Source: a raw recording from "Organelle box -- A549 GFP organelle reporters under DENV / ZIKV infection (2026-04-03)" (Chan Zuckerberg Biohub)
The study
Live A549 human lung adenocarcinoma cells, each well carrying one GFP-tagged organelle marker, were imaged in 3D on a spinning-disk confocal in two uninfected wells, a Dengue-virus-infected well and a Zika-virus-infected well. The collection allows organelles to be compared over time with and without infection.

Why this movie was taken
It is one field from uninfected control well A1, one of 18 uninfected fields with this marker; nobody chose it for what it shows. Left grey panel: GFP-tagged LAMP1, a marker for lysosomes, as a maximum projection that may not span the cells' whole depth, shown with gamma 0.7; the brightest parts can saturate. Right grey panel: label-free phase of the same field, one plane. The archive's predicted nucleus and membrane channels are not shown. Scale 0.352 µm per pixel. There are only 4 frames, at 0, 6, 12 and 18 h after the first; filming began a few hours after virus was added to the infected wells. Cells can move, divide or detach unseen between frames. Contrast is fixed, with no added correction for bleaching, drift or focus.

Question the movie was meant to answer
In uninfected cells, do the LAMP1 signal's brightness and distribution, and the cells' number, shape and position, change over 18 h, and if so how?

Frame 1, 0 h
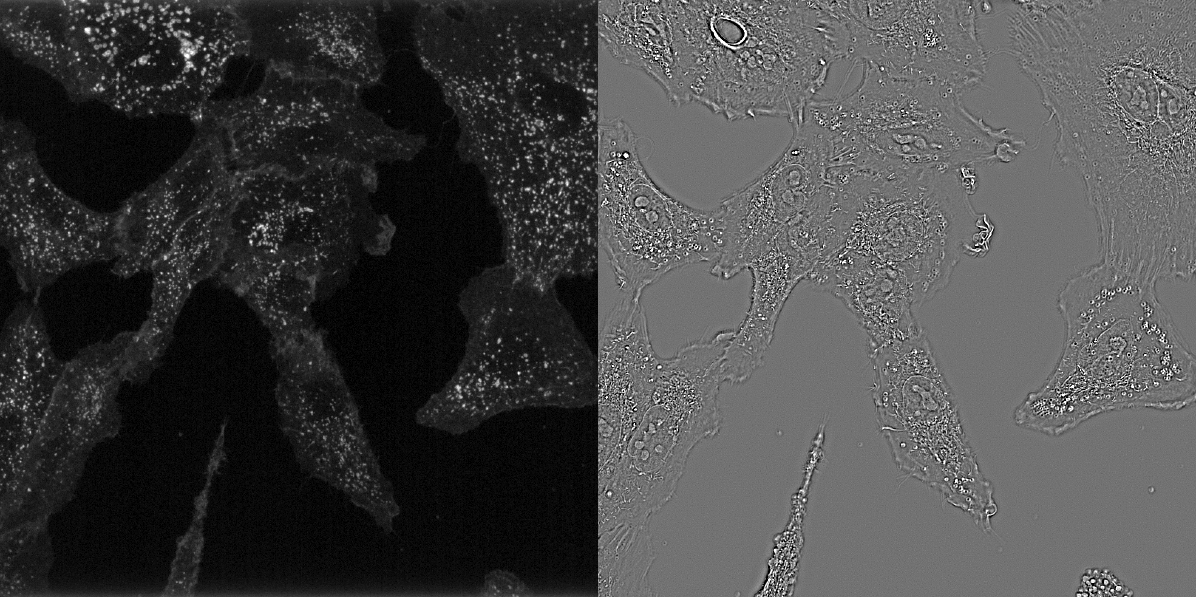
These A549 cells, derived from human lung adenocarcinoma, keep their degradative compartments in view through GFP-tagged LAMP1, a glycoprotein of the lysosomal and late endosomal limiting membrane. In mammalian cells generally, new LAMP1 leaves the Golgi and reaches lysosomes directly or, for the larger share, via the plasma membrane and endocytosis [PMC13193097]. Dynein draws lysosomes toward the nucleus and kinesins carry them outward, a balance set partly by nutrients [PMC8938454]. This uninfected field tests how much lysosomes and cells change over 18 h without virus, the baseline for judging Dengue and Zika effects.

At the start most cells are flat and adherent, touching in a loose network that covers about half the field and leaves room to migrate and divide. Nuclei with nucleoli are visible by phase. The exception is a compact, knobbly body cut off at the bottom edge, probably a rounded or blebbing cell; it might be near mitosis, newly attaching or stressed, and too little shows to say. Most cells carry many separate LAMP1 puncta spread through the cytoplasm, while a few hold brighter ones near the nucleus, largest in the upper-left cell, so lysosomal load or reporter expression already differs between neighbours. A faint continuous LAMP1 signal outlines cell bodies and edges, probably a surface pool, perhaps enlarged by overexpression. One slender, granular process has this diffuse signal but few distinct puncta; it may be a cell's trailing or retracting extension.

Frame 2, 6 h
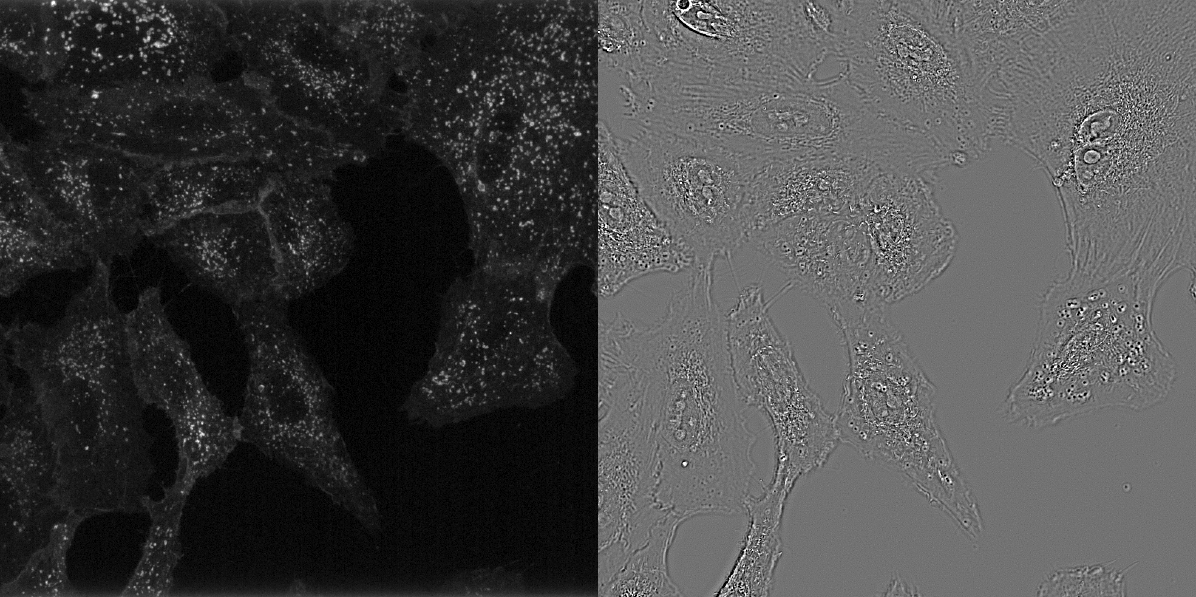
Over these 6 h the A549 cells migrate and spread, remodelling the loose network while staying attached. Cover rises from about 53% to 64% of the shared area, most strongly in the lower left, where it nearly doubles; upper cells also close much of the gap between them, probably by extending actin-driven lamellipodia. The knobbly body at the bottom edge appears to have flattened into a thin sheet, as a rounded cell does when it readheres. The spindle-shaped cell below the central group, already present at 0 h, keeps its place once drift of the field is allowed for. To its left the bridge between neighbouring cells has gone, and a narrow cell with a broad upper end and thin lower tail now lies across the sites of both the bridge and the slender process. Either could have become this cell, and the 6 h gap prevents tracking. No cell visible is clearly in mitosis, though an unseen division remains possible.

LAMP1 stays punctate, so lysosomes persist while their placement changes with cell shape: the narrow cell concentrates them toward its tail, and the lower-right cell spreads them somewhat more widely. The central group lacks the earlier brightest cluster, and the brightest puncta across the field are dimmer by about a sixth; bleaching or focus could contribute. Diffuse LAMP1 marks new contacts within this group about as strongly as it marked one contact at 0 h, probably because surface membranes abut or overlap there.

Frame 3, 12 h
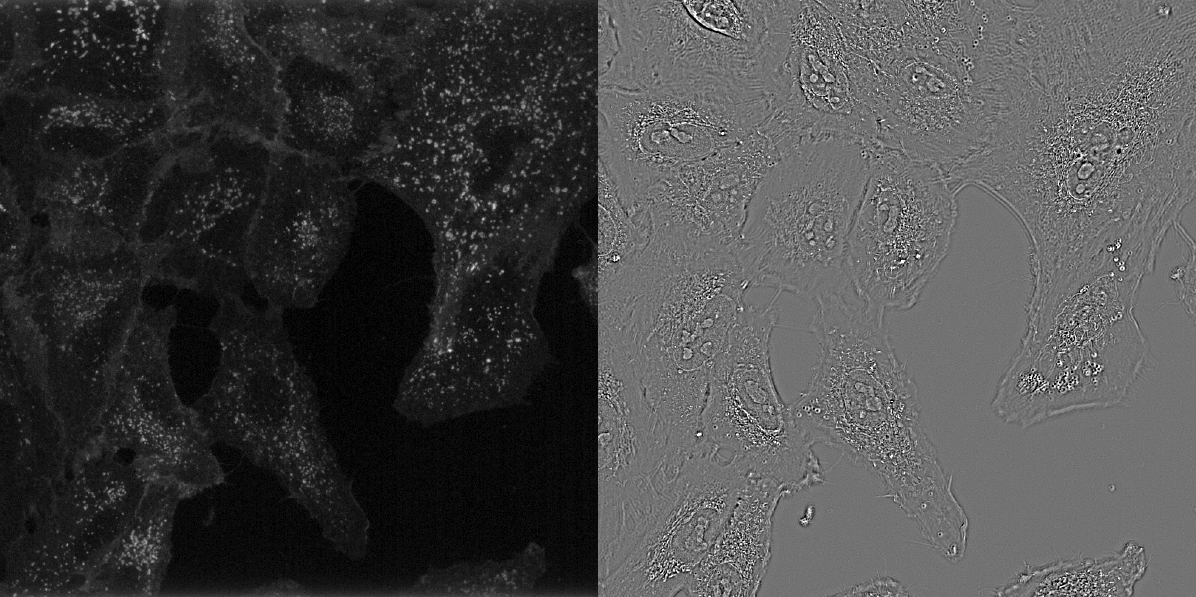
The cells keep moving and spreading, drawing the network tighter. At the lower left, cell bodies now cover most of the bare substrate, and the large right-hand cell has reached the central group through a narrow contact. It also appears to push a lobe with bright puncta down the flank of the lower-right cell, which has narrowed but stays attached. The spindle cell below the central group holds its position, but its tail tip is now blunter and edged with fine projections, probably retraction fibres or filopodia. Spreading cells also occupy more of the bottom edge. No cell is rounded up in mitosis, so migration and spreading explain the closure more directly than division, though six unseen hours leave division possible.

Lysosomes in the central cell beside the open space stay near its nucleus while the cell spreads: their median distance from the cluster's centre remains about 9 µm, much as at 6 h, but the cell around them is larger. The cluster therefore stands out more without needing extra inward transport, and a steady hold near the nucleus, probably by dynein or tethering, would suffice. The large right-hand cell keeps bright puncta widely dispersed, so there is no field-wide shift. The LAMP1-marked junctions inside the central group have faded, while the group's upper border has become brighter, so diffuse LAMP1 follows the changing contacts, probably as overlapping membranes rearrange.

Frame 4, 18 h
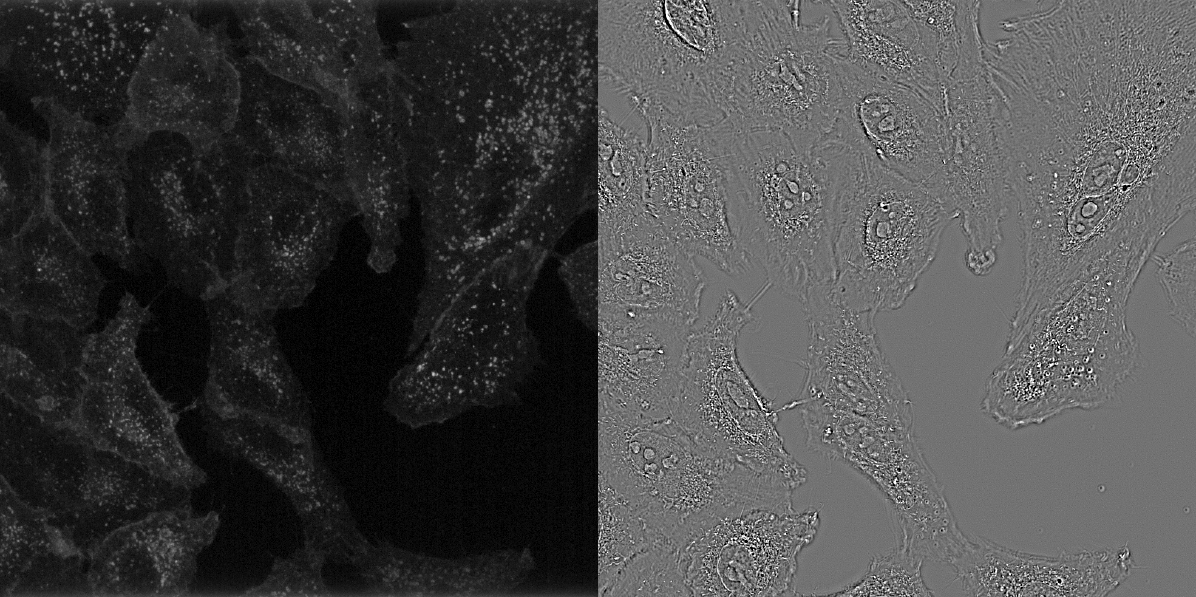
Division probably adds to migration in this interval: the spindle cell had one clear nucleus at 12 h, and two nuclei now lie in tandem there, separated by a LAMP1-marked boundary. Daughters of an unseen mitosis would explain this, with lysosomes inherited by both, but a cell moving in remains possible. The lower daughter or neighbour now reaches the cells below.

Elsewhere contacts are exchanged without a net loosening, since cells still cover about 72% of the shared area, as at 12 h. The narrow cell to the left of the pair draws away from its neighbours, leaving thin strands that are probably retraction fibres. The large right-hand cell has lost its narrow bridge to the central group, and a slender cell beside it, probably newly inserted between the two, ends in a rounded tip in the gap. A LAMP1-marked border now separates the large cell from the lower-right cell it flanks.

LAMP1 stays punctate. The central cell keeps its lysosomes near the nucleus. The large right-hand cell's outer sheet has lost more than half its detectable puncta per area while the region around its nuclei has not, which suggests inward transport in that cell, though thinning or fading of the sheet could contribute. The brightest puncta dim across the field, while the number of detectable puncta stays close to its starting value of about 2,000; bleaching, focus or less LAMP1 per lysosome could explain this. Thus uninfected cells rearrange substantially over 18 h without a uniform lysosomal redistribution.

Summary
Lysosomes, marked by GFP-LAMP1, form a punctate population whose placement follows each cell's changing shape, presumably through microtubule motors; the cells themselves crawl, spread and trade contacts. At 0 h, mostly flat A549 cells form a loose network over about half the field, most with scattered LAMP1 puncta and an upper-left cell with large bright ones. By 6 h, cells cover much of the lower left and close the upper gaps, a knobbly body at the bottom edge appears to flatten, and diffuse LAMP1, probably a surface pool, marks contacts in the central group. By 12 h, cells cover most of the left side, the large right-hand cell touches the central group and flanks the lower-right cell, and one central cell spreads while its lysosomes stay near its nucleus. By 18 h that bridge is lost as a slender cell occupies the gap, and two nuclei lie in the spindle-shaped cell below the central group, probably after an unseen division.

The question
Partly answered. LAMP1 stays punctate in all four frames, with close to 2,000 detectable puncta each time, but the brightest puncta lose roughly half their intensity by 18 h, in the upper-left cell and elsewhere. Three other uninfected fields, from both wells, dim by about 10 to 35%, so fading is part of the baseline; bleaching, focus and lower LAMP1 per lysosome are not separable, although the average bright punctum here hardly widens. Distribution changes cell by cell: the central cell holds its puncta near the nucleus from 6 h, and the large cell's outer sheet loses puncta by 18 h, with no uniform shift. After allowing for about 18 µm of field drift, cover of the shared area rises from 53% to 64% and then 72%, where it stays. By eye, about fifteen nuclei at 0 h become about twenty at 18 h; division and immigration cannot be separated. These few fields do not measure infection effects.

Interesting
1. The large right-hand cell seems to contain two adjoining nuclei, most clearly at 0 and 18 h, and keeps abundant bright puncta. It could be binucleate after failed cytokinesis, with lysosomal content scaling with cell size. Moderate to low confidence; overlapping cells or a lobed nucleus are possible. Test with DNA and membrane stains, and LAMP1 totals against cell volume.

2. The upper-left cell holds a smooth, sharply outlined oval body about 12 µm long at 0 h, within a LAMP1-poor zone surrounded by large puncta. It has no LAMP1 rim, which weakens the idea of a mature phagolysosome; a vacuole, an engulfed or overlying cell, or debris remains possible. From 6 h the sharply edged structure there contains nucleoli and is probably the nucleus itself. Low confidence. Test with 3D imaging, DNA stain and an acidity probe.

3. Diffuse LAMP1 moves between contacts: inner junctions of the central group are bright at 6 h and faint at 12 h, when the group's upper border brightens, and other borders are bright at 18 h. Newly made LAMP1 passing through the surface, lysosome exocytosis or overexpression could supply it, brightened by overlapping membranes. Moderate confidence in the change, low in its cause. Test by surface antibody labelling without permeabilisation, comparing endogenous LAMP1 and a membrane dye.

